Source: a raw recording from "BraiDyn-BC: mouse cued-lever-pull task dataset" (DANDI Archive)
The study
25 water-restricted, head-fixed mice were trained over 15 sessions to pull a lever after a tone for water, while the whole dorsal cortex was imaged through the intact skull. The same mice were also imaged at rest and, under anaesthesia, during sensory stimulation. The collection was made to relate cortex-wide activity to movement and learning.

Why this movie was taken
It is one of the awake resting-state recordings, from before the first training day: no tones or rewards, lever free to pull. Male VGluT1-Cre::Ai162 mouse VG1-GC#48, 173 days old; GCaMP6s in excitatory neurons reports population calcium, not single cells. Left panel: blue-excited fluorescence, fixed contrast. Right panel: blue minus violet dF/F (brighter = more active; some blood-flow signal may remain on vessels), against each pixel's 25th percentile in this clip, -4.2% (black) to +30.1% (white). Olfactory bulbs at top, visual cortex at bottom, left hemisphere on the left. Excerpt of 0-59.4 s, 199 frames, each averaging 9 raw frames (about 0.3 s). No scale. Lever pulls: 0.2, 6.6-6.9, 8.6, 15.7, 23.8, 24.5, 39.2, 39.5, 43.7-44.0, 46.7-46.9 s; lick-sensor contacts at similar times. Load-sensor movement is above session average in 0-4, 6-10, 14-18, 22-28, 38-42 and 44-48 s. Unselected; may be uneventful.

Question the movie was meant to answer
How does activity across the dorsal cortex vary at rest, and does it relate to the animal's spontaneous movements?

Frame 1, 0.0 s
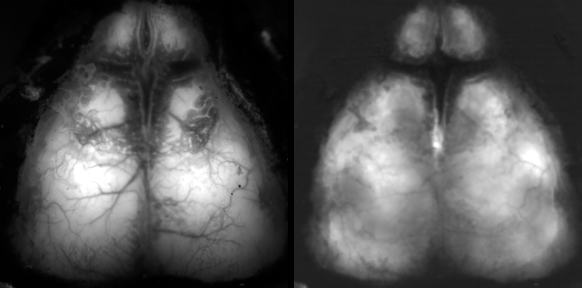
The dorsal cortex of this awake mouse is already broadly active as the clip opens. Its excitatory neurons carry GCaMP6s, which brightens when spiking lets calcium in; each pixel pools many cell bodies, dendrites and axons, and the signal fades over about a second or more. Thalamic input, long-range connections between areas, callosal links between hemispheres and arousal-related neuromodulators normally coordinate this activity, so at rest it rises and falls in large, often bilateral patterns. The recording asks whether those patterns follow movements the mouse makes unprompted, before it has learned the lever task.

Calcium is raised in both hemispheres, most strongly in lateral frontal and central-to-lateral cortex, probably including motor and somatosensory areas for limbs and face, with a peak at the right lateral margin. Medial frontal cortex beside the midline and medial posterior cortex are less active, and the olfactory bulbs are moderately raised. The mouse is moving and pulls the lever at 0.2 s, so motor output, touch and body-position feedback, and arousal could all contribute. Because GCaMP6s is slow, much of this calcium probably reflects activity before the pull. The intense midline spot lies along the sagittal sinus, so it may be residual blood signal rather than neuronal firing.

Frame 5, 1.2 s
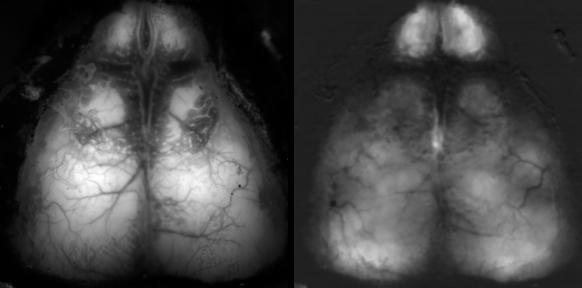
The cortical wave peaks and then collapses, while the olfactory bulbs stay active. Calcium climbs until about 0.6 s, when lateral posterior cortex, probably visual areas, and patches of central somatosensory cortex join the already active regions in both hemispheres. It then falls within about 0.6 s, most steeply in frontal and lateral cortex, leaving posterior cortex and a right central patch as the main cortical remnants. This staggered order suggests that visual or arousal-related drive outlasts the motor and body-sensory activity around the 0.2 s pull, though one event cannot establish the link.

The bulbs brighten over the first 0.6 s and remain high, so their excitatory mitral and tufted cells are probably driven by separate input, perhaps a sniffing bout. Pial vessels now stand out as dark branches, consistent with blood inflow following the activity; incompletely corrected absorption could exaggerate the fall. The sinus spot persists through it, supporting a vascular origin.

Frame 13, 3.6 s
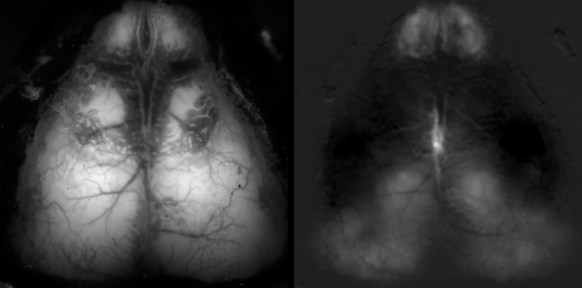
The cortex produces a second bilateral wave without another lever pull, so pulling is not required for activity this widespread. The mouse is still moving more than average, so limb, whisker or postural movements and the arousal that accompanies them could be driving it. Excitatory neurons in central and lateral sensorimotor cortex re-engage by 2.1 s, and activity is widespread by 2.4 s. Lateral posterior cortex, probably visual and neighbouring association areas, is strongest on the right at 2.7 s, when frontal activity is already fading.

By 3.3 s calcium has collapsed in frontal and lateral cortex, while paired central patches, probably trunk or hindlimb somatosensory or parietal cortex, and posterior cortex decline more slowly. This repeats the first wave's order, supporting longer-lasting posterior drive. Lateral sensorimotor cortex falls to the bottom of its range just as the pial vessels lose most of their dark contrast, so a drop in firing after the wave explains it better than blood inflow, though incomplete blood correction could contribute. The bulbs dim only at 3.6 s, again separately from cortex. The sinus streak outlasts the wave, as expected of a vascular signal.

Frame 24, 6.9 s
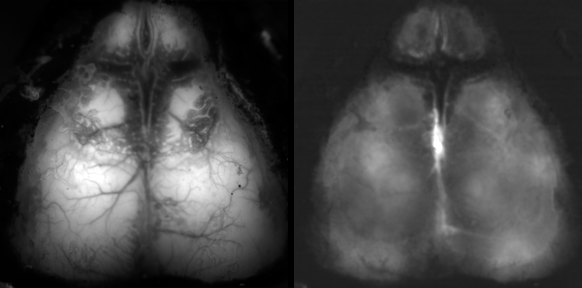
The cortex first settles into a quiet state, then is recruited almost everywhere at once around a lever pull. From 4.2 to 6.3 s, largely while movement is not above average, excitatory neurons stay near baseline; only the paired central patches and weak, fluctuating posterior activity remain. The lateral low-signal patches shrink slowly over seconds although the pial vessels are no longer dark, so they may reflect slowly recovering firing, or the blood correction itself, more than continued blood inflow.

Between 6.3 and 6.9 s, calcium rises across both hemispheres, strongest in left central-lateral sensorimotor cortex and lateral posterior cortex, probably visual areas. The pull at 6.6-6.9 s makes motor commands, limb feedback and a shared arousal signal likely drivers, but the onset is too coarsely timed to show whether cortex leads. The olfactory bulbs, which had fallen below baseline, now rise with cortex, perhaps through movement-linked sniffing, so they are not always independent. The sinus and a joining vessel brighten too, so this signal tracks the wave onset more than I suggested; blood or brain movement could contribute.

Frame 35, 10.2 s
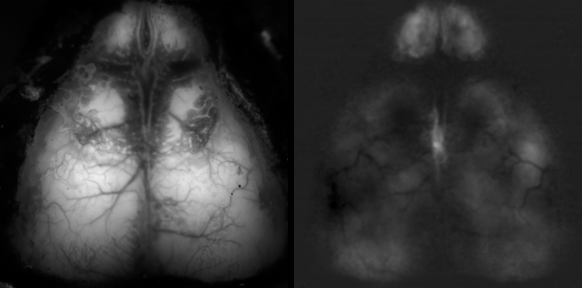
The cortex sustains activity through a movement bout with two pulls, then shuts down between 9.0 and 9.9 s. Excitatory neurons peak in both hemispheres near 7.5 s, most strongly in right lateral posterior cortex, probably visual areas. By 8.1-8.4 s this posterior activity has fallen sharply, while central-lateral sensorimotor cortex stays raised. After the 8.6 s pull, sensorimotor calcium rebounds by 9.0 s, most in the paired central patches, but posterior cortex lacks its earlier peak. Limb feedback and motor drive may therefore recur with each pull, whereas visual recruitment probably depends more on arousal or input at bout onset. This weakens my earlier view that posterior activity simply outlasts sensorimotor activity.

By 10.2 s only a right lateral somatosensory patch and weak posterior activity remain, with pial vessels dark again, consistent with delayed blood inflow. The bulbs climb until about 9.0-9.6 s and fade late, perhaps reflecting continued sniffing. The sinus brightens again near the second pull, making brain movement or blood more plausible.

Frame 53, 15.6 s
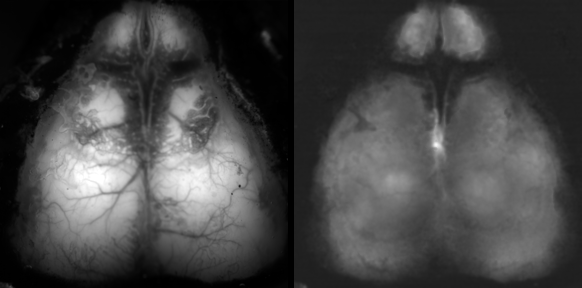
The cortex falls into its deepest quiet so far, flickers weakly, and is then recruited almost everywhere at once just before the next pull. At 11.4-11.7 s the olfactory bulbs rebound to about 10% while cortex rises only about 3% and movement is below average, again suggesting separate bulbar drive. By 12.6 s posterior cortex is below baseline, and the pial vessels' dark contrast has faded, as expected if blood volume recovers. From 13.8 s, excitatory neurons in central-lateral cortex, probably somatosensory, stay 2-3% above baseline on both sides. Posterior visual areas join at 14.7 s, strongest on the right, but fade again by 15.0 s. At 15.3 s calcium jumps in frontal, central, lateral and posterior cortex together, and by 15.6 s it is strongest in the paired central patches. The jump precedes the 15.7 s pull, favouring arousal, preparation or other body movement over lever feedback.

The sinus and its tributary veins darken at 14.4-14.7 s, then the sinus turns intensely bright. Blood filling or brain displacement could darken it, and a loss of blood could brighten it: in other awake mice, veins draining into the sagittal sinus lose haemoglobin as running starts (PMC11931294).

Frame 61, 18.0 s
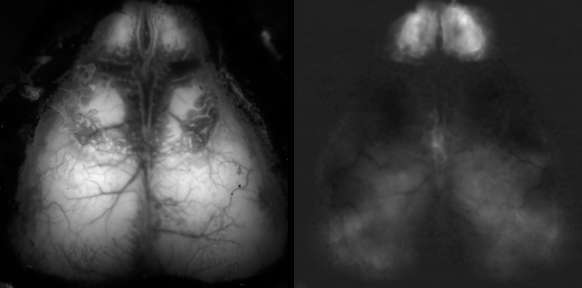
The cortical wave keeps building after the 15.7 s pull, then shuts down from front to back as the movement bout ends. Excitatory calcium strengthens until about 16.5-16.8 s, most in the paired central patches and lateral posterior cortex, probably trunk or hindlimb somatosensory and visual areas. Limb feedback and arousal could add to the drive that preceded the pull, though GCaMP6s lag also delays the peak.

Frontal cortex is already fading at 16.8 s, while central and posterior activity persists through 17.1 s, then falls steeply by 17.7 s. By 18.0 s a weak bilateral band joins these regions, with medial posterior cortex, probably retrosplenial, quiet. This revives the idea that posterior activity can outlast frontal activity. Vessels darken from about 16.2 to 17.1 s, consistent with blood inflow following the activity.

The bulbs peak near 16.5-16.8 s and stay high, again outlasting cortex. The sinus signal drops abruptly between 17.1 and 17.7 s, fitting brain displacement that reverses, or veins that refill, as movement ends.

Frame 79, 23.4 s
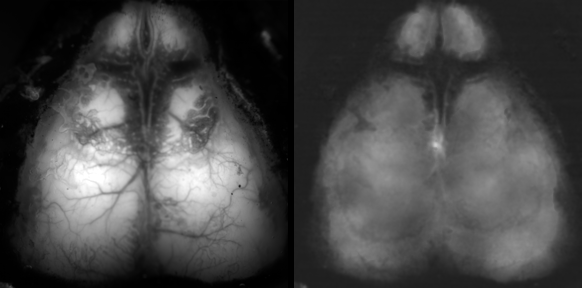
The cortex drops back into quiet after the movement bout, then switches on across both hemispheres before the next pull. At 18.9 s, as central and posterior activity collapses, excitatory neurons in frontal-lateral cortex, probably face and whisker sensorimotor areas, rebound weakly on both sides, perhaps from residual facial movement. From 19.8 to 22.5 s only faint, shifting local patches remain, including a brief right posterior one at 21.6 s; small resting assemblies probably still fire without recruiting the whole network.

Between 22.5 and 23.4 s calcium rises almost everywhere, including frontal cortex. Movement is above average in this period but the pull comes only at 23.8 s, again favouring arousal, preparation or other body movement over lever feedback. The bulbs fall to baseline by about 19.8-20.7 s and rise again by 22.5 s, ahead of cortex, perhaps as sniffing resumes.

The sinus is already darkening at 21.6 s, before above-average movement, so slow blood filling may contribute more than the onset displacement I suggested; it then brightens sharply with the wave.

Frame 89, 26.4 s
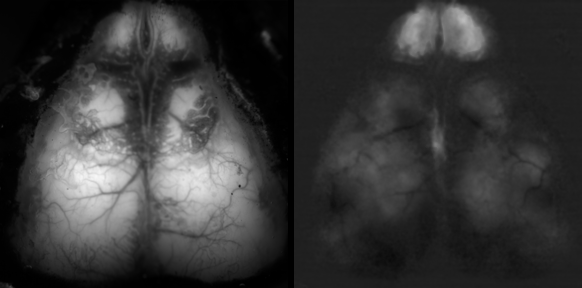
The cortex builds through a two-pull bout to a bilateral peak, then shuts down with posterior areas leading. After the 23.8 s pull, excitatory calcium concentrates in central-lateral sensorimotor cortex, and after the 24.5 s pull it climbs across both hemispheres to a peak near 24.9 s. By 25.5 s posterior visual areas are fading while frontal-lateral cortex and the paired central patches stay high. As in the earlier two-pull bout, repeated limb movement and its feedback probably sustain sensorimotor firing. The front-to-back shutdown at 18.0 s is therefore not a fixed rule.

Between 25.8 and 26.4 s nearly all cortex collapses, although movement in this period is still rated above average, so the coupling is not one-to-one. Pial vessels are darkest at 25.5-25.8 s, so blood inflow absorbing light could steepen the fall.

The bulbs dip at 24.0 s, recover, and stay high as cortex falls, again suggesting separate drive. The sinus and a posterior tributary flare at 24.9 s and fade before cortex, as expected if these veins briefly lose blood, or the brain shifts, with movement.

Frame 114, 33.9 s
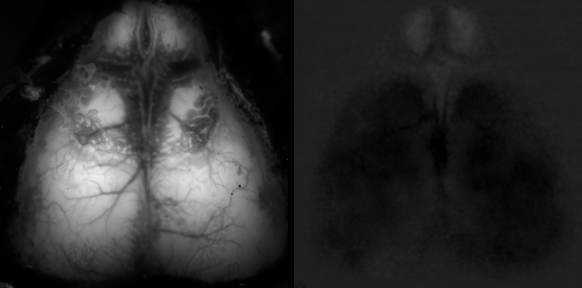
The cortex leaves the movement bout through one last partial rebound, then stays mostly quiet, with weak activity that never spreads to frontal areas. The collapse at 26.4 s was a dip: excitatory calcium rises again across most of both hemispheres at 27.0 s, strongest in central and lateral sensorimotor cortex and without a new pull. It drains last from the paired central patches, and central-lateral cortex falls below baseline on both sides at 28.8 s.

At 30.0 s faint paired lateral patches, probably whisker or face somatosensory cortex, are active, and at 30.3-30.6 s paired medial posterior strips, probably retrosplenial, join. Posterior visual areas then peak in both hemispheres at 31.8 s, at about 7-11%, with moderate central activity, but fade by 32.7 s without a pull. Posterior recruitment therefore need not lead to a cortex-wide wave. Edge relief on the skull at 31.2-31.8 s suggests a small movement that the sensor did not rate above average.

The sinus and veins stay dark after that relief disappears, favouring blood filling over displacement. The bulbs, below baseline at 31-32 s, climb to about 6-8% by 33.3 s as cortex quiets.

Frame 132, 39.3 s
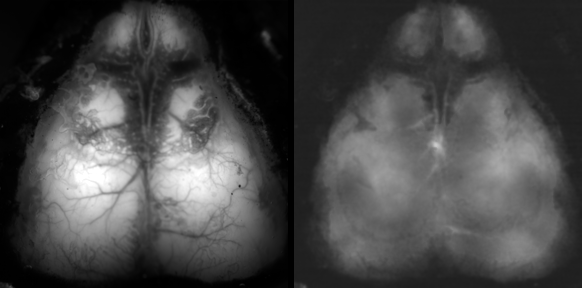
The cortex spends this rest period passing weak activity between separate bilateral networks, then is recruited almost everywhere around the next pull. Excitatory neurons in posterior visual areas rise first, nearly equally at 34.8 s, when edge relief suggests a small movement, and then more on the left to 35.4 s. Paired central patches and lateral somatosensory bands follow at 35.7-36.6 s, then medial posterior cortex, probably retrosplenial, at 37.5 and 38.1 s. In other mouse studies, resting activity also moves among such midline and sensory networks, coordinated by callosal and thalamic connections.

At 38.4 s cortex is still near baseline. At 39.0 s medial posterior and visual areas lead at about 5-6%, with frontal cortex at only 1-2%. By 39.3 s calcium is high across both hemispheres, including frontal cortex, and strongest in central-lateral sensorimotor cortex. With the pull at 39.2 s, the drive probably began before limb feedback, through motor commands or arousal, though the 39.0 s frame may overlap pull onset.

The bulbs stay below baseline while cortex flickers and recover with the wave, perhaps as sniffing resumes. The sinus and veins remain dark after the relief fades, again favouring blood filling, then brighten with the wave.

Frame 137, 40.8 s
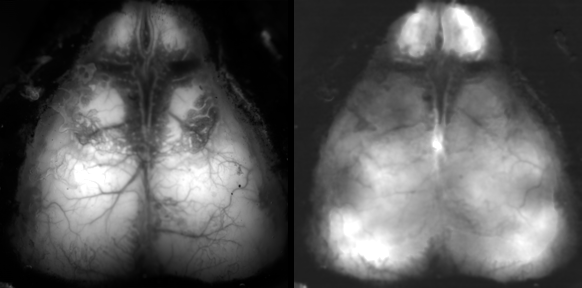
The cortex hands its strongest activity from sensorimotor to visual areas as the movement bout continues past its two pulls. Just after the 39.5 s pull, excitatory neurons in central-lateral cortex peak on both sides, strongest in the left central patch, probably limb somatosensory cortex, as expected if motor drive and limb feedback add together. Frontal-lateral cortex is high through 39.9 s, then fades. Lateral posterior cortex climbs from 40.5 s to match its highest earlier level at 40.8 s, now led by the left side, more than a second after the last pull. Visual recruitment is thus not confined to bout onset, as I suggested at 10.2 s; sustained arousal, as in other mouse studies, or continued body movement could drive it.

The bulbs brighten steeply alongside, perhaps through vigorous sniffing. Pial vessels darken from 39.9 s, consistent with blood inflow that may exaggerate the frontal decline. The sinus flares, vanishes within about 0.3 s and returns, which is too abrupt for slow blood filling alone and again implicates brain displacement.

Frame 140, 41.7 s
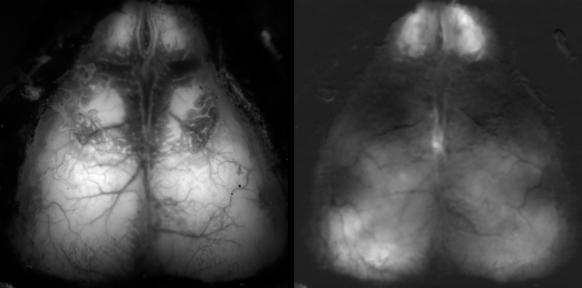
The cortex shuts down from front to back, with left visual areas the last strongly active region. Excitatory neurons in lateral posterior cortex hold their peak to 41.1 s, when the right side nearly matches the left, while frontal calcium is already falling. By 41.4 s the right visual area drops faster than the left, and by 41.7 s frontal cortex is near baseline and central somatosensory cortex only moderately active. This repeats the 18.0 s order, the reverse of the 26.4 s shutdown, and comes while movement is still rated above average. Shared arousal drive may be waning, with unequal local or visual input prolonging activity on the left.

The fall is quick for GCaMP6s, and pial vessels are dark through 41.4 s, so absorption by inflowing blood could add to reduced firing. The bulbs lose about a third of their signal after 41.1 s while cortex loses half, so they lag cortex again. The sinus weakens but persists, without the abrupt reversal seen earlier.

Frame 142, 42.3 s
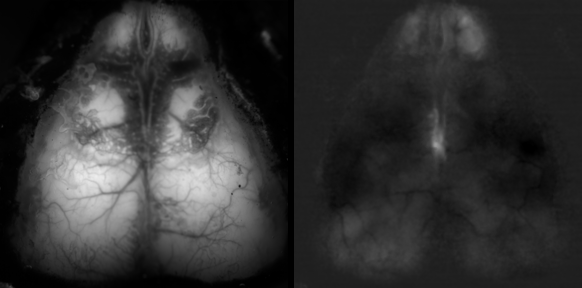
The cortex completes its shutdown, and the olfactory bulbs follow a fraction of a second later, as the above-average movement period ends near 42 s. Left visual cortex is still the most active cortical area at 42.0 s, about twice the right, and by 42.3 s it keeps only a weak residue of about 3%, against 1% on the right. The unequal drive that prolonged left-sided activity has therefore weakened but probably not ended. Lateral cortex on both sides, probably face and whisker somatosensory areas, drops below baseline, deepest in a small right lateral patch.

The bulbs fall steadily and at similar rates on both sides, from 15-18% at 41.7 s to 9-12% at 42.0 s and 4-7% at 42.3 s, so they outlast most of the cortex only briefly, perhaps because sniffing slows with the bout. So rapid and widespread a loss is quick for GCaMP6s; blood absorption could add to reduced firing, though the pial vessels are already losing their dark contrast.

Edge relief on the skull fades over this interval while the sinus stays bright, so displacement alone does not explain its signal here; a low blood content in the sinus could, since more blood would darken it.

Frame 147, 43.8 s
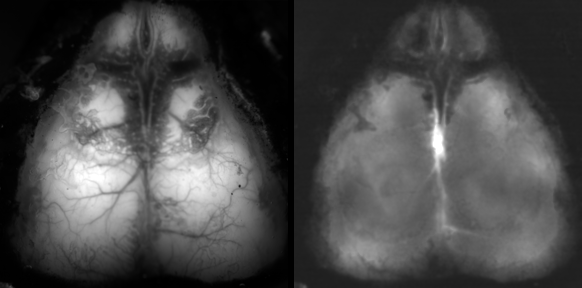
The frontal cortex leads a new bilateral wave, the first clearly front-first recruitment in this clip. After 42.3 s, central-lateral somatosensory cortex sinks further below baseline until 42.9 s, deepest on the right; the pial vessels are no longer dark by then, so low firing probably accounts for most of it, with some residual blood absorption possible. Visual cortex keeps a weak residue, about twice as strong on the left, that fades by 43.2 s.

At 43.5 s excitatory neurons in paired frontal-lateral areas, probably motor cortex for forelimb, tongue or face, brighten to about 12% while the paired central patches stay low. By 43.8 s calcium has risen across both hemispheres, including lateral and posterior cortex. The pull starts at 43.7 s, so this fits preparation or motor command before limb feedback, perhaps with licking, though each frame spans 0.3 s and the 43.5 s frame may overlap pull onset. Posterior or central cortex thus need not initiate a wave.

The bulbs, below baseline on the left by 42.9 s, recover only at 43.8 s, after frontal cortex. The sinus stays steady until then and flares with a posterior tributary, so it follows the wide recruitment or movement, not the frontal onset.

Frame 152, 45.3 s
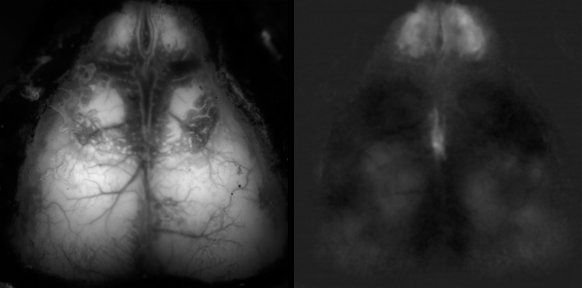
The wave passes from frontal to central and posterior cortex, then collapses front first, within about 1.5 s. Excitatory neurons in frontal-lateral cortex peak near 44.1 s, as the paired central patches, still low at pull onset, brighten. By 44.4 s frontal calcium is fading while the central patches and visual areas are near their peak, and they remain the strongest regions through 44.7 s. This order fits motor command followed by limb feedback and arousal, though a shared drive with different area-specific delays would look similar.

By 45.3 s frontal-lateral and medial posterior cortex, probably retrosplenial, are below baseline, with faint central and visual residues. The period is rated above average for movement, so coupling is again loose. Pial vessels darken only slightly, most at 44.7 s, so blood inflow could exaggerate the fall but is unlikely to be its main cause.

The bulbs climb steeply from 44.4 s and stay high as cortex empties, perhaps through sniffing. The posterior sinus and tributary lose their flare by 44.4 s, before cortex, while the anterior sinus streak persists.

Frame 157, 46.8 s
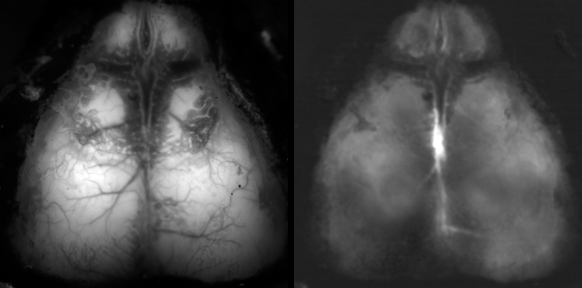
The cortex sinks into one of its deepest troughs, then re-engages about half a second before the next pull. Through 45.9 s, frontal and lateral cortex on both sides sit at the bottom of their range, probably mostly from low firing, since the pial vessels are no longer dark, although some residual blood absorption may contribute. Most of this deficit disappears by 46.2 s, far faster than the lateral patches refilled after the trough at 3.6 s, so renewed excitatory firing probably lifts the signal.

At 46.2 s paired frontal areas and right posterior visual cortex brighten weakly. By 46.5 s the right visual area leads, frontal-lateral bands are active, and left visual cortex is quiet. Preparation and arousal may thus engage separate networks in parallel, unlike the front-first start at 43.5 s. With the 46.7-46.9 s pull, calcium rises across both hemispheres, strongest in central-lateral sensorimotor cortex; left visual and left medial posterior cortex lag, at about half the right side or less.

The bulbs fall by 45.9 s, so they outlasted cortex only briefly, and recover with the pull. The sinus and its tributaries flare only then, again following wide recruitment or movement.

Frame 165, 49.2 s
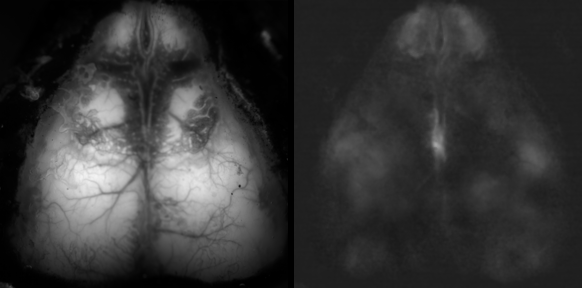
The cortex peaks just after the pull, collapses as the movement bout ends, then makes a small bilateral rebound in body-sensory areas. At 47.1 s excitatory calcium is highest in frontal-lateral and central-lateral sensorimotor cortex, consistent with motor drive plus limb feedback. Left visual cortex reaches only about half the right, and medial posterior cortex, probably retrosplenial, barely joins, so on the left these areas were weakly recruited rather than merely lagging, as I wrote at 46.8 s. Frontal cortex has largely emptied by 48.0 s, while right visual cortex and a right lateral patch, probably whisker or face somatosensory, outlast it.

At 48.6 s the paired central and lateral patches peak again at about 7-12%, with frontal and visual areas weaker, and they fade by 49.2 s. With movement no longer above average and no pull, this may reflect small whisker or postural movements, or spontaneous thalamocortical activity, and it resembles the rebound at 27.0 s.

The bulbs peak near 47.4-48.0 s and decline, again later than cortex. The posterior sinus and tributary flare is gone by 47.7 s, but the anterior streak persists after the wave, so it does not report cortical firing.

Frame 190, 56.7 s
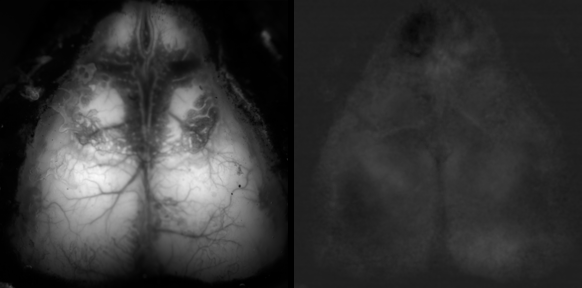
The cortex returns to rest, its activity confined to separate networks that never build into a cortex-wide wave. At 49.8-50.4 s central and then posterior cortex lie below baseline on both sides, probably from low firing, since the pial vessels are not dark. By 51.6 s excitatory neurons in right visual cortex are strongly active, at about 12-15%, with a much weaker left counterpart and medial cortex, while edge relief on the skull suggests a small movement. Without a pull or above-average movement, this again shows that right-led visual recruitment need not spread forward.

A left lateral patch flashes at 51.9 s, and by 52.8 s activity has moved to paired lateral bands, probably whisker or face somatosensory cortex, and medial posterior strips, probably retrosplenial, while right visual cortex has already dropped to about baseline. The medial strips brighten again at 53.7 s and 55.5-56.4 s. By 56.7 s weak activity of about 3-4% lingers in paired central cortex and a right posterior patch.

The bulbs sink to their deepest at 53.7-54.3 s, perhaps as sniffing stops; by 56.7 s the right has recovered further than the left. The anterior sinus streak fades from 50.4 s and is gone by 52.2 s, and the sinus stays dark after the relief fades, favouring slow blood filling.

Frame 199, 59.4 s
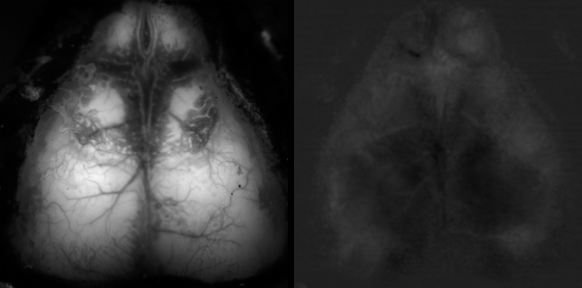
[59.4 s] The olfactory bulbs activate strongly while the cortex engages only a brief, selective bilateral network, then both return to rest. By 57.6 s excitatory neurons brighten in the bulbs, right more than left, along paired medial strips, probably retrosplenial and neighbouring midline cortex, and in paired far-lateral posterior patches, perhaps auditory or temporal association areas. Central somatosensory cortex instead dips on both sides, so this is not a weak version of the pull-related waves. Sniffing, a sound or a brief arousal shift could trigger it, with callosal and thalamic links probably coordinating the two sides.

The cortical pattern largely fades by 58.2 s, while the bulbs stay high through 58.5 s and approach baseline by 59.4 s, the clearest sign yet of separate bulbar drive. The posterior sinus does not flare, so its signal follows neither bulb nor local cortical activity. Without a pull or above-average movement, rest here still contains organised activity, whereas the broadest waves in this clip mostly accompanied movement bouts.

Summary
Excitatory neurons across the dorsal cortex alternate between quiet, patchy activity and brief bilateral waves, probably coordinated by thalamic, callosal and neuromodulatory inputs. Waves spread around pulls at 0.2, 6.6-8.6, 15.7, 23.8-24.5, 39.2-39.5, 43.7-44.0 and 46.7-46.9 s, and without a new pull at 2.1-3.3 s and, more weakly, at 27.0 s, both during movement periods. They usually engaged sensorimotor and visual areas in both hemispheres. Several, such as those at 15.3 and 23.1 s, began almost everywhere within one 0.3 s frame, but medial posterior and visual cortex led at 39.0 s and frontal cortex at 43.5 s. Waves often collapsed within a second. Pial vessels darkened during and just after waves but had mostly lost that contrast when lateral cortex was lowest, so the troughs probably reflect low firing more than blood inflow.

Between bouts (about 10-13, 19-22, 28-38 and 49-59 s), weak activity moved among paired visual, body-sensory and midline areas without recruiting the whole cortex. The olfactory bulbs usually joined the waves, a fraction of a second behind cortex, and also brightened largely alone at 11.7, 33.3 and 58.2 s. At 59.4 s, bulbs and cortex are near rest, with central cortex below baseline on both sides.

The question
The movie answers this partly. Resting activity varied from small bilateral networks to cortex-wide waves, and activity followed movement closely at the scale of bouts: across the thirty 2-s periods, mean cortical signal and body movement have a rank correlation of about 0.85, and resting recordings from two other mice gave 0.58 and 0.90. Activity rose before the 15.7 and 23.8 s pulls, so lever feedback alone cannot explain it. Moment to moment the coupling is looser: cortex fell quiet at 26.4 and 45.3 s within periods rated above average, and selective networks activated at 31.8, 51.6 and 57.6 s without such movement. Movement and arousal cannot be separated here, and slow GCaMP6s, 0.3-s averaging, coarse movement ratings and residual blood signal limit timing and causal claims. About eight waves in one mouse cannot establish a rule.

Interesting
1. The olfactory bulbs have partly their own schedule. They lagged cortex by about 0.3-0.6 s, as in the two other mice, and stayed high at 58.5 s as cortex faded. Sniffing could drive mitral and tufted cells, since fast sniffing acts like a stronger odour on both in awake mice (PMC6306510); I am fairly sure of the separation, less of its cause. Record respiration, then block the nostrils.

2. Wave order varies between pulls. Frontal cortex led at 43.5 s, but medial posterior and visual cortex brightened first at 39.0 s. Different mixtures of motor preparation and arousal could explain this; confidence is low to moderate. Align many pulls with pupil, face and limb video at the full frame rate, then silence frontal cortex optogenetically.

3. Visual cortex is often unequally active. The right side led at 7.5, 46.5-48.0 and 51.6 s, the left at 40.8-41.7 s. Eye position, one-sided visual input or local state could bias it; I am fairly sure of the imbalance but unsure whether it is entirely neuronal. Test with eye tracking, darkness, a calcium-insensitive fluorophore control and electrodes in both hemispheres.

